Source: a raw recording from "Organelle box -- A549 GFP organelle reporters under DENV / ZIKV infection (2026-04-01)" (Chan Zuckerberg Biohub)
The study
Live A549 human lung adenocarcinoma cells, each well carrying one GFP-tagged organelle marker (SEC61B, TOMM20, EEA1 or CLTA), were imaged in 3D on a spinning-disk confocal. Wells were uninfected or given Dengue or Zika virus. The collection allows organelles to be compared between infected and uninfected wells over time.

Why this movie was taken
It is one field of an uninfected control well (D1), one of 17 uninfected fields with this marker; nobody chose it for what it shows. Left: GFP-tagged CLTA, a marker for clathrin-coated vesicles, as a maximum projection that may not span the cells' whole depth, gamma 0.7, fixed contrast; the brightest parts can saturate. Right: label-free phase, one plane, reconstructed from brightfield. 0.352 µm per pixel. Only 4 frames, at 0, 6, 12 and 18 h after the first; in infected wells filming began a few hours after virus was added, dose not given. Cells can move, divide or detach unseen between frames. Bleaching, drift and focus are uncorrected. Fields of one well may overlap and are not independent replicates.

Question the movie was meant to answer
Without virus, what do the CLTA signal, cell shape and cell coverage look like at each time point, and does anything change over 18 h?

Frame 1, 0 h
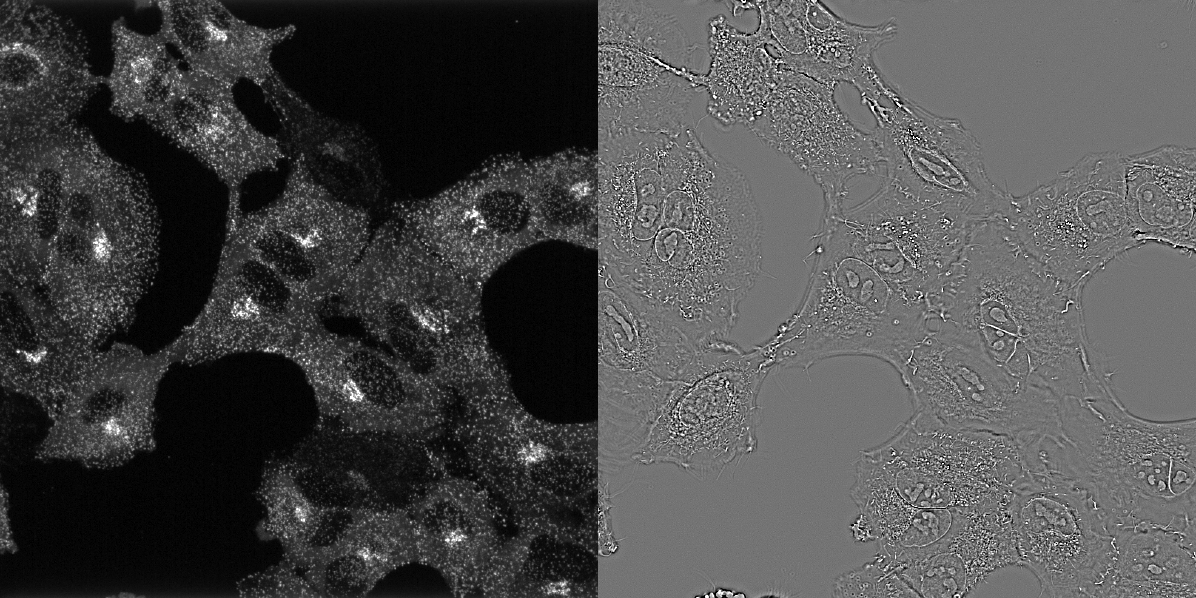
These A549 lung carcinoma cells carry GFP on clathrin light chain A, a subunit of the triskelions that assemble into coats on budding membrane. From other work, coated pits at the plasma membrane internalise receptors and nutrients within about a minute, flat plaques last several minutes (PMC2731173), and coats at the trans-Golgi network and endosomes sort cargo toward lysosomes. Dengue and Zika viruses commonly enter by the clathrin route, so this virus-free well shows how the system and cell layer behave over 18 h of culture alone. At six-hour intervals, the movie can report the distribution of coats but not individual budding events.

At the start, both clathrin pools are evident: CLTA puncta are scattered across the spread cells, and most cells hold a dense cluster beside the nucleus, probably trans-Golgi and nearby endosomes. The projection cannot assign each punctum to surface or interior. Nuclei exclude most of the signal, and a diffuse haze probably includes unassembled clathrin. A spindle-shaped cell at the upper free edge and a separate cell beside the lower bay carry only about a quarter of the typical signal, suggesting uneven tagged-protein levels. One large cell facing the left cleft has two nuclei beside a single cluster and may be binucleate.

The cells look healthy, flat and attached, with clear nucleoli in phase. They form a connected sheet covering about 62% of the field, and its smooth, concave free edges suggest tension between adhesion sites, leaving open space for spreading, migration and division.

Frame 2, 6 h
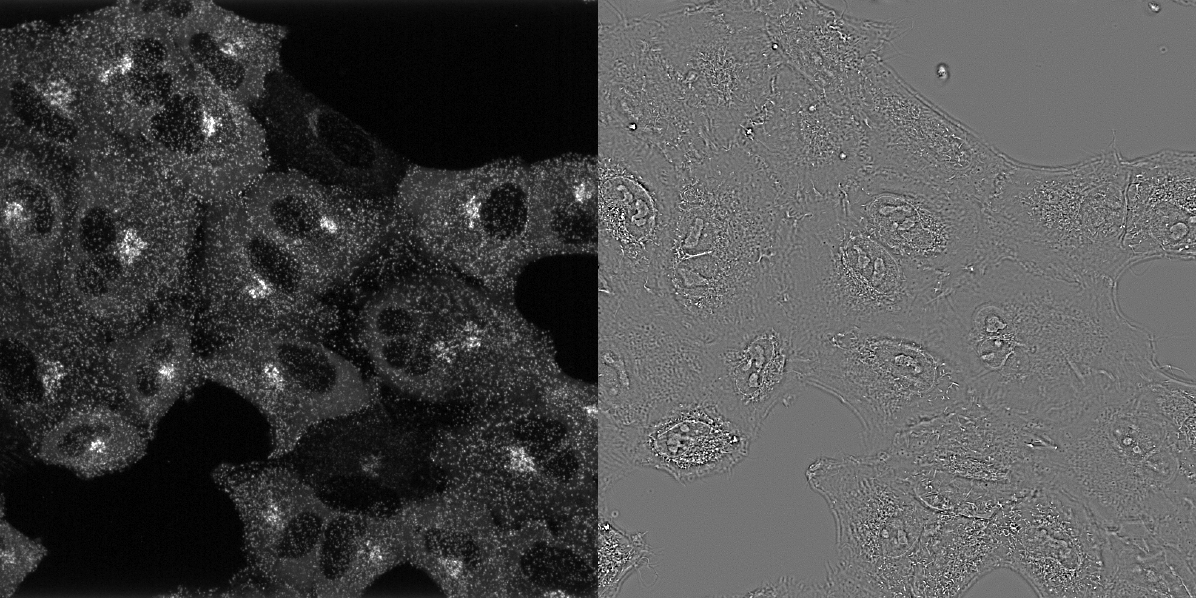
The cell sheet has closed much of its open space, with coverage rising from about 62% to 74% of the field: the long cleft between the left-hand cells and the central bridge is gone, the smaller gaps nearby have sealed or shrunk, and the opening at the right margin has lost more than half its area. The upper free edge has hardly advanced. Spreading and migration probably account for most of this, driven by actin at the free edges, and a broad lamella now fans from a cell bordering the lower bay. Division or arrivals from outside the field could also contribute, but no mitotic cell is caught here. Some newly covered areas hold sparse puncta and little haze, as expected if the cells there are thin.

Clathrin organisation holds through this rearrangement. Puncta still fill the spread cells, and most nuclei keep a compact CLTA cluster beside them, so the probable trans-Golgi pool travels with its nucleus. The dim spindle-shaped cell has broadened yet remains dim, supporting a stable difference in tagged-protein level. The large left-hand cell keeps its two nuclei beside one cluster. One cell at the lower-left edge looks more compact and granular in phase; whether it is retracting, stressed or preparing to divide is unclear.

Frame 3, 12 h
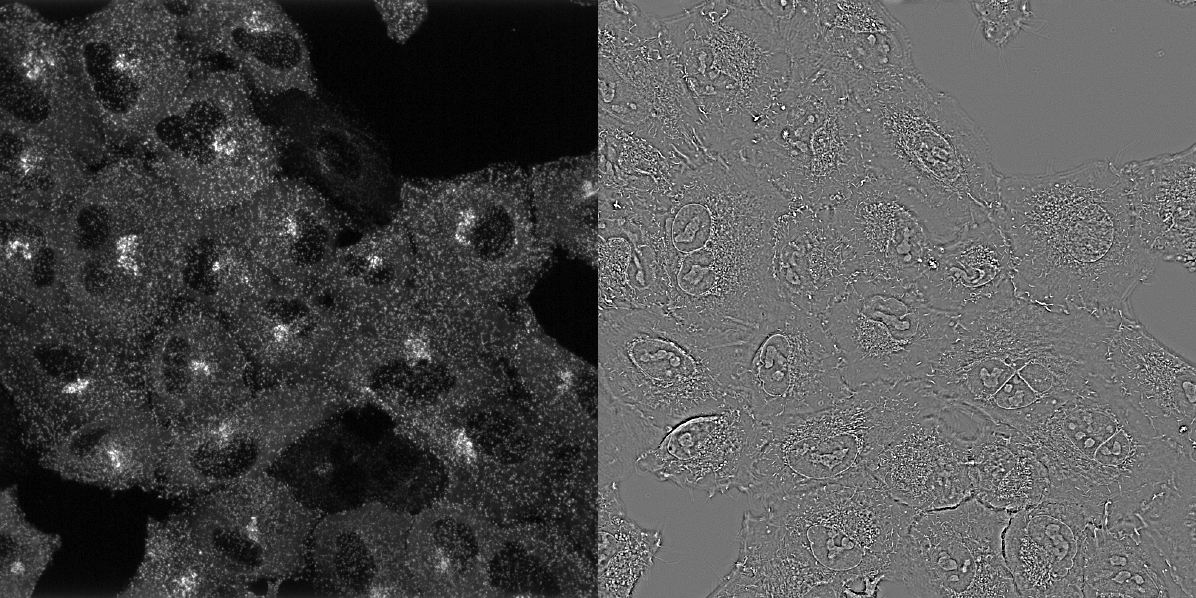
The sheet is now filling in as well as spreading. Nuclei rise from roughly two dozen to just over thirty by eye and pack the centre, the small lower gap has closed and the larger lower bay has shrunk to about a third of its 6 h area. The upper space remains open, though the tip of a new cell is entering along its far side, so immigration does contribute. Proliferation probably contributes too, although no mitosis is caught. The best candidate is the low-CLTA cell beside the lower bay: where one dim cell lay, phase now shows two compact cells side by side, with a faint CLTA cluster clear in one. Daughters sharing one parent's cytoplasm and tagged gene would both be dim, but sister identity is inferred. A small signal-free opening, about 130 µm², has appeared against this pair inside ground that was covered, as if cells there had drawn in.

Coat organisation persists despite crowding: puncta remain dispersed and most nuclei keep a juxtanuclear CLTA cluster, so any divided cells have probably reassembled their Golgi-region pool. The upper dim cell also stays dim and single. The compact lower-left cell, if the same one, remains attached with a clear nucleus, weakening the idea that it was detaching.

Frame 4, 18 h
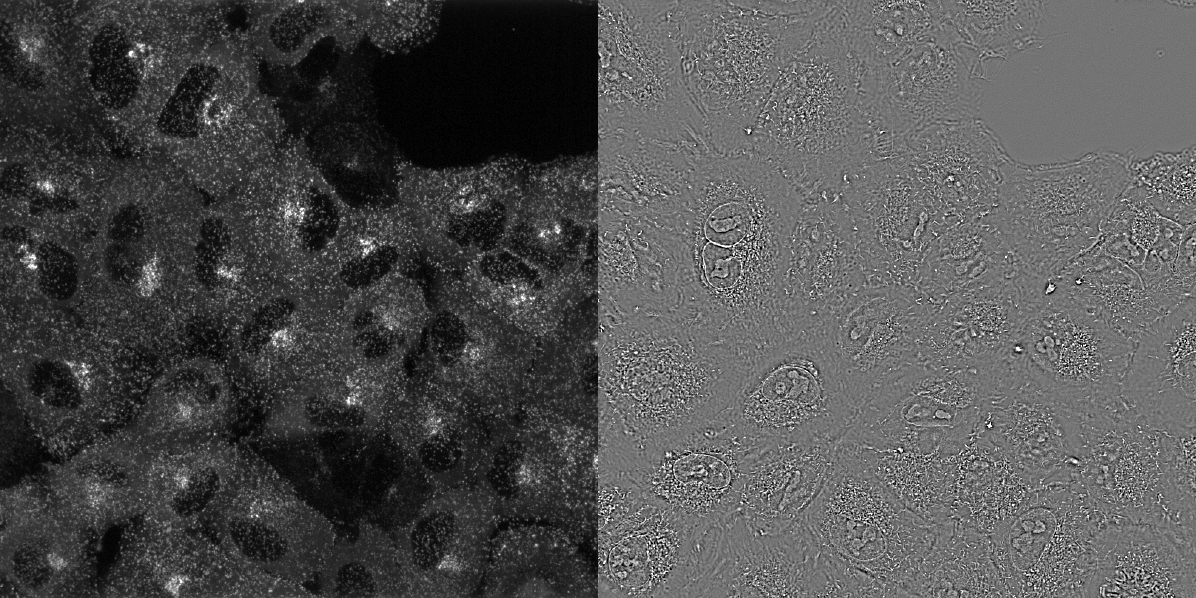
The sheet is now close to confluent, covering about 89% of the field: cells have filled the lower bay and the notch at the right margin, leaving slits and the upper opening, which has narrowed as cells along its top edge joined the layer. Spreading probably closed the gaps, with added cells helping. Several nuclei now crowd beside the right margin where one large cell dominated, through division, immigration or both. The clearest division candidate is the upper dim cell: two adjoining low-CLTA cells now lie there, each with a nucleus and a faint cluster, as daughters would. A domed cell cut by the lower edge shows no excluded nucleus or cluster and may be rounding for mitosis, but this is unresolved.

CLTA puncta remain dispersed, and most cells keep a juxtanuclear cluster. The brightest parts of the clusters are weaker again, continuing a gradual fade since 0 h, and puncta fade slightly too. Puncta are as sharp as before, so general loss of focus is unlikely. The haze has not dimmed, so bleaching is an incomplete explanation unless thicker, crowded cells offset it; coats could also be holding less clathrin. The left-hand cell has held two adjoining nuclei beside a single cluster at every time point, so it is probably binucleate rather than a freshly divided pair.

Over 18 h without virus, coverage and crowding change far more than clathrin organisation, a baseline that infected wells must be judged against.

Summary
These A549 cells run clathrin coats in two main places: coats scattered over the plasma membrane and endosomes, and a dense pool beside the nucleus, probably trans-Golgi and nearby endosomes. GFP-CLTA shows both at 0 h, when the cells form a connected sheet over about 62% of the field, with wide gaps and concave free edges. By 6 h (74%) they have closed the left cleft, more than halved the right opening and sealed or shrunk smaller gaps, probably mainly by spreading and migration. By 12 h (82%) more nuclei pack the centre, the lower bay is a remnant and a new cell is entering from the top. By 18 h (89%) only slits and a narrowed upper opening remain. Nuclei rise from roughly two dozen to the mid-thirties by eye, so cell number rose by immigration and probably division, though no mitosis is confirmed. Puncta and juxtanuclear clusters persist throughout, showing that cells keep or rebuild this organisation while they move and crowd. Their brightest parts fade gradually from 0 h onward. Individual coats turn over within about one to several minutes in other work (PMC2731173), so these frames show the maintained pattern, not trafficking rate.

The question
Largely answered for this field. At 0, 6, 12 and 18 h the uninfected cells keep dispersed CLTA puncta, and most keep a juxtanuclear cluster. Coverage changes clearly: 0 versus 6 h shows the cleft closing, and 12 versus 18 h shows the lower bay and right notch filling. Cells change from edge-bounded, stretched shapes to members of a crowded layer, without widespread rounding or detachment. Cluster and punctum peaks weaken stepwise while the haze does not, and puncta stay equally sharp, so general defocus is unlikely; bleaching, thicker cells and redistribution cannot be separated. Three other uninfected fields fade similarly. Division, vesicle number and endocytic activity are not resolved. One field cannot represent the well, and infected fields were not compared.

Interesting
1. Low-CLTA patches persist at all four times, at about a quarter of typical signal. One dim cell is replaced by two adjoining dim cells by 12 h, and the other by 18 h. Tagged-protein level may be inherited, through lower expression or a different tagged-allele number. Persistence is fairly certain; inheritance is better supported by two pairs but still inferred. Frequent imaging with lineage tracking, then total-CLTA staining and genotyping of sorted clones, would test it.

2. A left-hand cell holds paired nuclei beside one CLTA cluster at all four times. It may be binucleate after failed cytokinesis, with both nuclei sharing one Golgi region. Fairly sure; membrane, DNA and Golgi labels would separate this from two overlapping cells or one lobed nucleus.

3. Juxtanuclear clusters fade from the first interval, well before confluence. Other uninfected fields fade similarly, including one only about three-quarters covered at 18 h and one whose coverage rose little, so near-confluence is not needed. Repeated exposure or time in culture is more likely, but confidence is low. A fresh, unexposed field at 18 h, at matched exposure and full depth with a trans-Golgi marker, would separate bleaching from a real shift of clathrin off coats.

